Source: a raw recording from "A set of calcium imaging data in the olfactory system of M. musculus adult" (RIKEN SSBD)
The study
The authors use in vivo two-photon imaging of GCaMP at several stages of the adult mouse olfactory system, and compare activity during nasal airflow (natural breathing, artificial sniffing or continuous flow) with activity during odors at several dilutions.

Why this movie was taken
It is one recording of a concentration series (octylamine and 'Pna', probably phenethylamine) in a tracheotomized mouse, and is the blank trial without odor, as inferred from the file name. Mitral/tufted cells of the olfactory bulb, probably their dendrites in glomeruli (inferred), carry the calcium sensor GCaMP3. Artificial sniffing, one cycle per 0.6 s (inferred). Both panels show the same 509 x 24 µm strip. Top: fluorescence in gray. Bottom: change from the 48-53 s mean; black none, red to yellow to white increase, blue to cyan decrease. There are 207 frames, 0.106 s apart, each the mean of 3 scans, from 48.0 to 69.8 s of a 73 s recording. Stimulus times are not recorded; odor trials of the series are inferred to start at about 55 s. Motion and bleaching are not corrected, and the blur and averaging limit fine or fast detail.

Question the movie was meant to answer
Without odor, does fluorescence along the strip change over time, including with the sniff cycle or around 55 s, and if so where?

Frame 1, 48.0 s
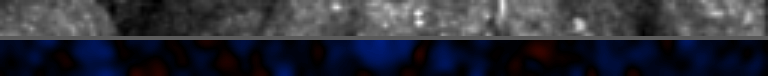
Mitral and tufted cells, the bulb's output neurons, fill this strip with GCaMP3, probably in dendritic tufts inside glomeruli. The rounded, finely granular patch at one end, cut off sharply by a dim gap, looks like one glomerulus. The longer granular stretch beyond the gap probably spans several more, and its small bright spots could be dendrite cross-sections or somata.

In each glomerulus, sensory axons sharing one odorant receptor release glutamate onto these tufts, while periglomerular and short-axon cells restrain them. Depolarization admits calcium, which GCaMP3 reports with some delay; in beating heart cells it rises in about 60 ms and decays in about 220 ms [PMC4630588]. Tracheotomy separates nasal airflow from breathing, so the artificial sniff, about every 0.6 s, sets the drive. In other work, olfactory sensory neurons also respond mechanically to airflow, and bulb output neurons lock to sniffs without odor [PMC7378796], so clean air alone may pace some glomeruli. This blank asks whether that happens here, and whether anything changes near 55 s without odor.

At 48.0 s no tufts are strongly active. The first glomerulus, mid-strip and far end all average 3-4% below their 48-53 s mean, while the dim gap and the tufts beyond the narrow bright streak sit within about 1% of theirs. Such a shared, regional dip could be a trough between sniffs, but one frame cannot tell.

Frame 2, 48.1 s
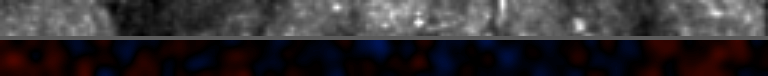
The mitral and tufted tufts at the two ends of the strip are starting a small calcium rise. In 0.1 s the first glomerulus goes from about 3% below its mean to 2% above it, and the far end from 3% below to 3% above. The mid-strip tufts lift less, from about 4% to 1% below, their large dip shrunken but not gone. A sniff could do this if airflow excites the sensory axons of some glomeruli earlier or more than others, since each glomerulus pools one receptor type and, in other work, receptor types differ in airflow sensitivity. GCaMP3 rises faster than it decays, so a 0.1 s onset is plausible.

The rise looks patchy at fine scale, but averaged over a glomerulus-sized region it is several times the frame-to-frame noise of about 1%. Tissue movement or a slight focus shift could still mimic it. The uneven pattern argues only against a uniform brightness change. Sniff drive would be supported if the same ends rise again about 0.6 s later.

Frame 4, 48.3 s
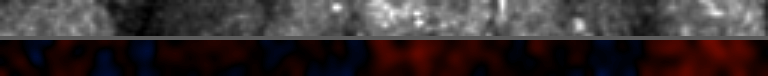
Three groups of mitral and tufted tufts, in the first glomerulus, the bright mid-strip stretch and the far end, now share a small calcium rise. All three crest at 48.2 s, at about 4, 5 and 8% above their means. By 48.3 s the first glomerulus has faded to about 1%, while mid-strip and the far end still hold 4 and 7%. A brief burst of glutamate from airflow-excited sensory axons, probably one sniff, would give such a rise, and small differences in when each receptor type is driven or inhibited would stagger its fading.

The dim gap rises by only 1-2% and the tufts beyond the narrow streak by about 1% or less. The edges of the active groups lie close to dim borders in the resting fluorescence. That fits separate glomeruli with different receptor input better than a brightness change across the whole field, though a local focus shift remains possible.

The rise that began at both ends at 48.1 s has therefore grown, and has recruited mid-strip about one frame later.

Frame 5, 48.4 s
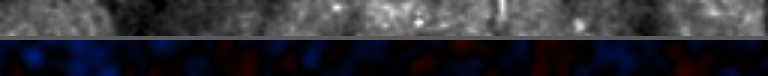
The calcium rise in the mitral and tufted tufts is ending in all three groups. Within 0.1 s mid-strip falls from about 4% above its mean back to it, the far end from 7% to its mean, and the first glomerulus, already fading, to about 4% below. A brief burst of sensory input that has stopped would do this, as pumps and exchangers clear dendritic calcium and local interneurons cut the response short.

The fall is quick but not beyond this sensor. In beating heart cells GCaMP3 decays in about 220 ms [PMC4630588], and in octylamine trials of this same strip the tufts fall by 10-15% of resting fluorescence in 0.1 s between sniffs. A fall below the mean means only that the 48-53 s average already includes some calcium signal, not that the tufts are inhibited.

The first glomerulus leads the fall. A small focus shift could still contribute. Sniff drive predicts that the same tufts rise again around 48.8-48.9 s.

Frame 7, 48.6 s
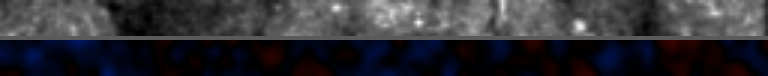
The mitral and tufted tufts pass through a shared trough and begin to recover. At 48.5 s the first glomerulus averages about 7% below its mean, mid-strip 4% and the far end 3%. By 48.6 s they stand at about 3% and 2% below and 1% above. This is the likely gap between sniffs, when receptor axons release less glutamate and calcium drains from the sensor. Inhibition by periglomerular cells could deepen it. The far end recovers first and the first glomerulus last.

The dim gap and the tufts beyond the streak stay within about 2% of their means, so a uniform brightness dip is unlikely. The far end's change of sign within 0.2 s is only about 4%, well within what these tufts do in odor trials, so it need not be noise or movement.

The movie opened in a similar dip at 48.0 s, so trough to trough takes about 0.5-0.6 s, close to one sniff. A single cycle is still thin evidence.

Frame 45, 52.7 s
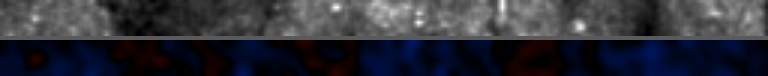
Mitral and tufted tufts in the first glomerulus, the bright mid-strip stretch and the far end are following the artificial sniff. Since 48.6 s they have risen and fallen together seven times, cresting near 48.8, 49.5, 50.0, 50.6, 51.2, 51.8 and 52.4 s, one cycle per 0.6 s. They are back in a trough, about 3-4% below their mean, at 52.7 s. The predicted crest at 48.8 s came, and in the far end was the strongest, near 10%. Airflow-excited sensory axons probably release a glutamate pulse onto these tufts each cycle.

The swing is about ±5% in the first glomerulus and ±4% in the other two. It falls to 1-2% in the dim gap and under 1% in the tufts just beyond the narrow bright streak, which argues against a uniform brightness change. Rise and fall are nearly symmetric, as a smooth airflow cycle blurred by a slow sensor would give; odor-driven cycles in this strip look the same.

The mid-strip crest trails the first glomerulus by roughly 30 ms on average, less than one frame. Far-end crests shrink after the first two. Resting fluorescence looks much as at 48.6 s, so no lasting activation has built up.

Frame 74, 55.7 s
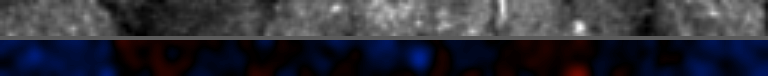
Mitral and tufted tufts in the first glomerulus, mid-strip and far end complete five more sniff cycles, cresting near 53.0, 53.6, 54.2, 54.8 and 55.4 s. Both ends and mid-strip are below their mean again at 55.7 s. The rhythm passes 55 s without a break, and no sustained rise follows yet.

The far-end tufts change most. Their level sags from about 53 s, so three crests in a row barely reach the mean. They then jump from about 8% below at 55.1 s to 9-10% above at 55.3-55.4 s. On this cycle they lead: mid-strip is still low at 55.3 s, and peaks at 55.5 s as the first glomerulus fades. In odor trials of this strip the first responses appear at 55.2-56.0 s, so a change in airflow when a valve opens could have driven this single larger burst.

Tissue shift is the rival explanation for that burst. Between about 54.7 and 55.3 s the fine pattern of dendrites alters from the tufts beyond the gap to the far end, and the mid-strip spots fade for longer than one sniff. The tufts beyond the streak follow a different course, about 3% above their mean at 55.1 s.

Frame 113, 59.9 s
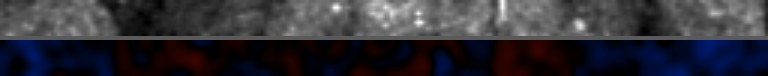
The first glomerulus's mitral and tufted tufts have become more active while still cycling with the sniff. Their crests grow from about 5% at 56.0 s to 7-9% at every cycle from 56.6 to 59.6 s, above any earlier crest, and their average level rises by about 3%. The troughs return below the mean each time, as at 59.9 s. The tufts of the dim gap and those beyond the streak also drift up by about 1-2%.

This starts about a second after 55 s, when odor trials of the series have begun to respond, though there the strongest groups rise by tens of percent. A small change in airflow when a blank valve opens, or a trace of odor in the line, could raise the drive. The dendrites' fine pattern looks similar to that at 48-49 s, when this glomerulus was dimmer, so a focus shift explains the rise poorly.

The mid-strip tufts trail the first glomerulus by about 30-45 ms; at 59.7 s they are still 4% up as it fades. The far end keeps its rhythm from a lowered level, averaging 5-7% below its mean. Such opposite offsets argue against uniform bleaching; slow focus drift or less tonic input could explain the far end. No odor-sized, strip-wide activation has developed.

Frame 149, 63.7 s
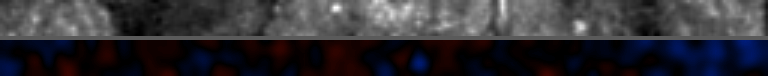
The first glomerulus's mitral and tufted tufts return toward their earlier activity while the sniff rhythm goes on. Their crests are still 7-9% at 60.2 and 60.8 s, fall to about 5% at 61.4 s and reach only 3-5% from 62.0 to 63.2 s. If extra airflow or a trace of odor had raised their drive, it has now gone; in odor trials of this strip most of the response also ends between about 61 and 63 s. The fine pattern of dendrites in this glomerulus changes too, but only from about 62 s, after the crests have begun to shrink.

The mid-strip tufts run slightly later, with their tallest crest, about 8%, at 62.6 s. In the last cycle they and the first glomerulus peak together at 63.2 s, fall below their mean by 63.5-63.6 s and start back up at 63.7 s, with mid-strip fading slightly later. The average lag of some 20-40 ms persists but is less than one frame.

The far-end tufts follow the same rhythm from a lowered baseline, averaging about 4-5% below their mean. Less tonic drive or adaptation could do this, but slow focus drift is at least as likely. One mid-strip spot also stays dim while its surroundings rise, and the tufts beyond the streak have lost most of their earlier positive offset.

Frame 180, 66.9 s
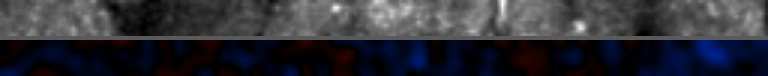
The mitral and tufted tufts are still cycling with the artificial sniff, nearly 12 seconds past 55 s, with no sustained strip-wide rise. Crests come near 63.8, 64.4, 64.9, 65.6, 66.2 and 66.8 s. In the last cycle the first glomerulus, bright mid-strip and far end sink to a shared trough at 66.5 s, climb from 66.6 s and peak at 66.8 s, most clearly in the first glomerulus. That is six 0.6 s cycles after the 63.2 s peak, as airflow-paced glutamate release would predict. The dim gap and the tufts just beyond the streak barely follow, so a uniform brightness change remains unlikely.

The rhythm in the first glomerulus is weaker than before, with crests of only about 2% at 64.4-65.6 s, recovering to 4% by 66.2-66.8 s. Its input may have dipped, or some dendrites may have left focus.

The far-end tufts reach their deepest trough, about 11% below their mean, at 65.9 s, then rise to about their mean at the 66.8 s peak, apart from one low patch. Their lowered baseline has not simply kept deepening.

The first glomerulus drops from its peak to just below its mean within 0.1 s, about 5%, no faster than odor-driven tufts fall in this strip. Movement need not be involved in that fall.

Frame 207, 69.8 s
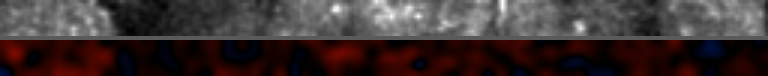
The mitral and tufted tufts complete five more sniff-length cycles by the end of the movie. The first glomerulus, mid-strip and far end are mostly above their mean at 69.2 s, reach a trough at 69.5 s and are at or near a crest at 69.8 s, five 0.6 s cycles after the 66.8 s peak. Airflow-excited sensory axons remain the likeliest pacemaker. The first glomerulus recovers first, with mid-strip catching up only at 69.8 s.

Rise and fall look nearly symmetric. A smooth airflow cycle blurred by the sensor gives such a shape, and tufts driven by octylamine in this same strip show it too, so symmetry is not a sign of movement. In one of those trials the first glomerulus loses its rhythm after the odor while the far end keeps cycling, as expected if the cycle is neural.

The tufts beyond the streak stay above their mean through the trough and change little, probably because their input is weakly airflow-driven. One mid-strip spot stays low nearly throughout. The fine pattern of dendrites changed across the strip from about 67 s, suggesting a slow tissue shift rather than local calcium loss.

Without odor, then, the tufts show a regional, sniff-paced rhythm, with no sustained strip-wide activation in this last stretch.

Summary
Each glomerulus gathers sensory axons carrying one odorant receptor, and these release glutamate onto mitral and tufted dendrites, where GCaMP3 reports calcium. Local interneurons restrain these dendrites. Tracheotomy leaves the artificial sniff to set nasal airflow, so clean air can pace glomeruli whose axons respond to it.

Here, tufts in the first glomerulus, mid-strip and far end rise and fall once per 0.60 s through the whole movie, about 36 cycles, by roughly ±5, ±4 and ±4%. Mid-strip trails the first glomerulus by about 30 ms. The dim gap follows by 1-2%, the tufts beyond the streak by less than 1%. Sideways tissue shifts at the sniff rate are only about 0.1 µm. In an octylamine trial of this strip the first glomerulus loses its rhythm after the odor while the far end keeps cycling, which movement would hardly do. Slower changes lie on top: the first glomerulus is raised from about 56 to 61.4 s, and the far end sinks from about 53 s and, apart from a burst at 55.3 s, averages about 5% low after 56 s. The fine dendrite pattern also shifts about every 6 s.

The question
Yes. Without odor, fluorescence changes mainly as a sniff-paced rhythm in the first glomerulus, mid-strip and far end, most likely airflow-driven calcium activity. Around 55 s the rhythm continues unbroken and no odor-sized, strip-wide activation starts. Two smaller changes follow. The far end jumps from 8% below to 10% above its mean at 55.1-55.4 s, for one cycle. Then the first glomerulus crests at 7-9% from 56.6 to 60.8 s, against 2-6% before and after. Both fall within the time odor trials respond (from 55.2-56.0 s to about 61-63 s), so a valve-linked airflow change or trace odor is possible. Without sniff and valve traces, a second blank or motion correction, chance and axial tissue shift are not excluded.

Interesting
1. The tufts just beyond the streak barely follow the sniff, yet rise by about 50% with octylamine 1:100. Their sensor and synapses work, so weak airflow sensitivity of their receptor, or inhibition that flattens steady input, is likelier than poor expression. High confidence in the pattern, low in the cause. Test: vary airflow, align trials to a pressure trace, and block local inhibition.

2. The first glomerulus's larger cycles at 56.6-60.8 s may be a blank-valve response. Its dendrites' fine pattern resembled that at 48-49 s and after 68 s, when it was dimmer, so focus explains this poorly. Moderate confidence in the rise, low in the cause. Test: repeat blanks with the valve switched, unswitched and at shifted times.

3. The far end keeps cycling from a lowered level: its crests near 69.2-69.8 s reach its mean while its troughs stay about 8% low. Slow focus drift or reduced tonic input could do this. Low confidence. Test: image several depths alongside a calcium-insensitive fluorophore.

